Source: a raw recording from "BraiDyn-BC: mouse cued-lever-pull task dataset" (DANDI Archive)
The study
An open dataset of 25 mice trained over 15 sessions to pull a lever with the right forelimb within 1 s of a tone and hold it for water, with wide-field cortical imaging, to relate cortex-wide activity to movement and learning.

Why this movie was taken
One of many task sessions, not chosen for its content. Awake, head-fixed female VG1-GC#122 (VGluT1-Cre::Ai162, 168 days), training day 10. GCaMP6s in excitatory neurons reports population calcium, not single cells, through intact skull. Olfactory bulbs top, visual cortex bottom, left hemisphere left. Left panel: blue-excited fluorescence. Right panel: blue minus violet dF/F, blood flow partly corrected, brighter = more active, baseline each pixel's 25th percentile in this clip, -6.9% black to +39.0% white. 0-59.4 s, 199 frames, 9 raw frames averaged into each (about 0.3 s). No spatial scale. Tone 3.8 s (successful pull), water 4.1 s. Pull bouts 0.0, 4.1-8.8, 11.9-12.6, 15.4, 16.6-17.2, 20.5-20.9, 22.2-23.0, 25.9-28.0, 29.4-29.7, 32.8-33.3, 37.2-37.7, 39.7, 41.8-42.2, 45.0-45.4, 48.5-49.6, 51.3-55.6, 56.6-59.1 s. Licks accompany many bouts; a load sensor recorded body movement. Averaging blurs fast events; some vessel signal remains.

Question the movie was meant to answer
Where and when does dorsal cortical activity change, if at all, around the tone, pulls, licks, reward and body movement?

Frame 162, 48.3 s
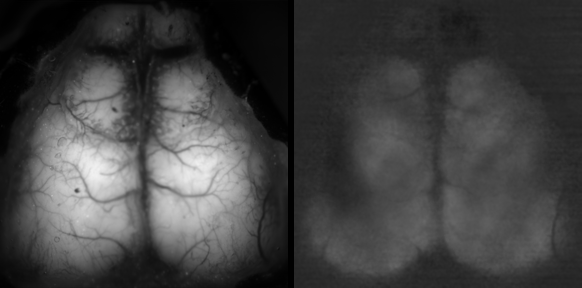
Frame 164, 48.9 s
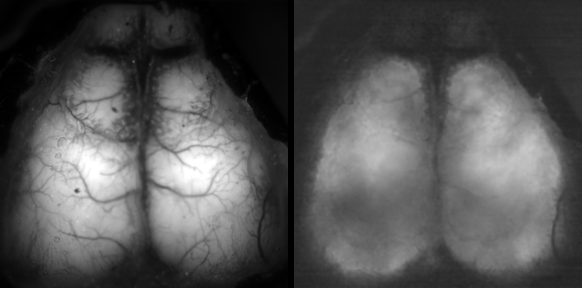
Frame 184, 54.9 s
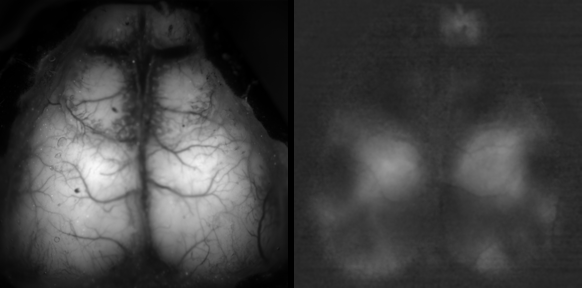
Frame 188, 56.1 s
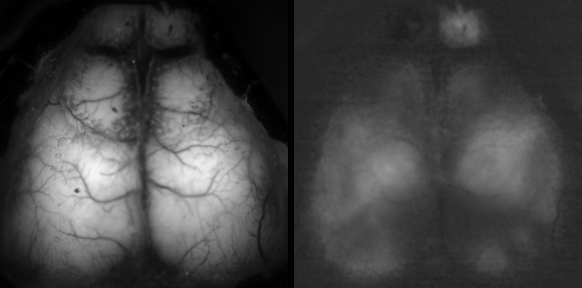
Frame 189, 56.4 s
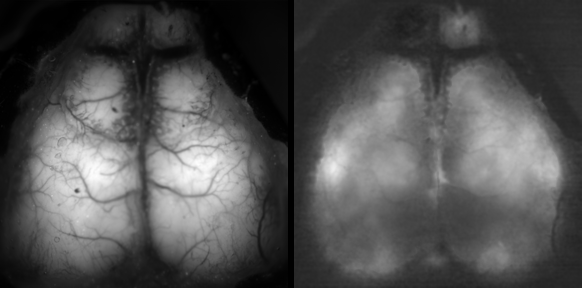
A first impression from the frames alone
The limb patch contains two subfields that take turns within one long bout. Seen: the left peak sits toward the lateral, anterior edge of the limb territory at 50.7-52.5 s but nearer the midline and further back at 54.9-55.8 s. Pull-related hot spots at 23.4, 37.8, 42.3 and 45.6 s also favour the anterolateral part, clearest on the right, whereas late or post-pull activity at 28.8, 33.9 and 59.1 s favours the medial part. The 4.8 s rewarded peak is also medial on the left. Established: in mouse somatosensory cortex the forelimb area lies anterolateral to the hindlimb area. Inference: early pull activity may be forelimb drive, while the sustained discs are partly hindlimb or trunk, reflecting bracing. This could explain why a right-forelimb pull rarely gives a lasting left bias.

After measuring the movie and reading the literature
Inner limb patch outlasts outer in long pulls
In one mouse's long lever pulls, activity in the limb region of the cortex shifted towards an inner patch, probably the hindlimb area, in 11 of 11 pulls on the left side, but not consistently in short pulls.

The tests that would name these fields and find their cause could not be run: paw stimulation, atlas registration and limb video were not available here. The one bracing test available, body load, came out against it in two of three sessions. What follows is about where and when activity is seen, in one mouse, with weak support from two others.

In the flagged bout the brightest point on the left stays near (83,158) until 53.4 s. It then moves about 10 px towards the midline and back by 53.7 s, ending near (98,166) at 59 s. The difference between the sites swings from +5.9% to -3.8%, well above frame noise. Drift, saturation and the violet subtraction do not explain it. Both sites are in one movie with fixed per-pixel baselines, which cannot reverse a difference over time. Averaging nine frames blurs only about 0.3 s. The 60-s excerpts do limit the number of bouts.

The sites belong to separable fields, found in 3 of 3 sessions of this mouse and as similar pairs in 2 of 3 other animals. From start to end, 11 of 11 long bouts shift medially on the left at the nearer site and 10 of 11 at the far one; 7 of 7 without the main movie (p=0.017), and 7 of 7 in the two other mice, only marginally significant.

Short pulls are the comparison. At fixed times after onset, 10 of 11 long bouts shift, against 18 of 33 short pulls, which is chance (p=0.0014; without the main movie p=0.001). The right hemisphere agrees (10/11 against 18/33), though its start-to-end change was not significant raw. Long bouts begin with more activity, but amplitude-limited sets still differ (-5.5% against -1.0%).

Several results narrow the claim. The main movie alone does not separate long from short at the far site (p=0.11). The lateral field fades in only 7 of 11 bouts; elsewhere both fields rise and the medial rises more. The whisker field loses even more ground, so a broad lateral-to-medial gradient is possible. The fields are highly correlated, so they do not "take turns". The early lateral phase precedes the bout.

Geometry suggests forelimb and hindlimb S1, using published targets and my rough scale; this is inference. Licking is unlikely alone, since all 5 long bouts without a water drop shift.

The nearest paper, the dataset's own, reports different decay in MOs, MOp, SSpul and SSpn in one session, and Fig. 7c by its caption maps pull-aligned activity. Left as new is the relative medial gain in long pulls. The next step is SSp-ul against SSp-ll in all 25 mice, with lever, load and video.

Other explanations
1. Subregions of one forelimb map (distal against proximal, or S1 against M1). For: peaks also occur at an intermediate site (83,158). Against: a compact separate ICA disc, spacing near published fS1-hS1 distance. About 25%.

2. Slower local calcium or network decay in the medial field. For: its trace is slower in all 5 movies tested, though barely so in rec_16130936. Against: the shift is at chance in short pulls (18/33) and small with matched starting amplitude. About 15%.

3. A broad gradient: lateral cortex (whisker, forelimb) is transient at movement onset and medial cortex sustained, from general arousal or whole-body movement. For: the whisker field shows the same or larger change against the medial one (10/11). Against: the medial field is a compact disc. Overlaps with the best explanation as to cause; about 30% for the cause.

4. Licking or reward posture. For: most long bouts have licks, 6 of 11 follow a water drop. Against: 5/5 bouts without a water drop shift, and the field stays high in lick-free 53-56 s. About 15% as main cause.

5. Blood-flow residue, motion, saturation, baseline or averaging. For: blue-only check ambiguous in rec_16130761 (medial pixels at ceiling, sign-dependent). Against: checks and consistent blue-only direction in rec_16130763. About 5%.

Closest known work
PMC12307678 (opened, nearest): same data; sustained MOp/SSpul/SSpn after reward against fast MOs. Left as new: a medial gain over the anterolateral limb field within long, but not short, pulls.

PMC10097678 (opened, passages): wide-field imaging of passive forelimb displacement in mice holding a manipulandum; activation covers anterolateral fS1 and M1, and fS1 and hS1 are separate silencing targets with coordinates. Differs: passive displacement, and no sustained hS1 against fS1 contrast in the passages read.

PMC9671502 (opened, passages): wide-field imaging of self-initiated lever pulls, including forelimb cortex; concerns activity before movement.

PMC7179949 (abstract only): unmixing wide-field movies into regions; method analogue.

PMC8285666, PMC8186564 (abstracts only): transient against sustained activity in other cortical regions and tasks; same kind of contrast.

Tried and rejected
- Body load as driver: no consistent correlation (rho -0.05, 0.58, -0.06). 2-s bins are coarse.
- My earlier wording "lateral fades, medial holds" as a general rule: the lateral falls in only 7/11 long bouts; without the main movie it falls in 3/7. It holds for the average of 11 bouts, weighted by the main movie.
- Right hemisphere: start-to-end raw changes not significant (7/11 and 8/11 negative, p=0.11 and 0.14), but significant after removing mean activity and at fixed times (10/11).
- Long bouts start from higher activity (15.0 against 6.4%); an amplitude-limited comparison still separates them, without a p value.
- Other mice, long against short: only 2 short pulls, not testable; in rec_16130786 its one short pull shifted as much as the long bouts (-4.5 against -4.0).
- Strict alternation: rejected, correlations 0.88-0.97.
- Blue-only: supportive in rec_16130763, ambiguous in rec_16130761.
- ROIs were chosen after seeing the main movie and many contrasts were tried without correction.
- PMC6608481 was not in the open collection.

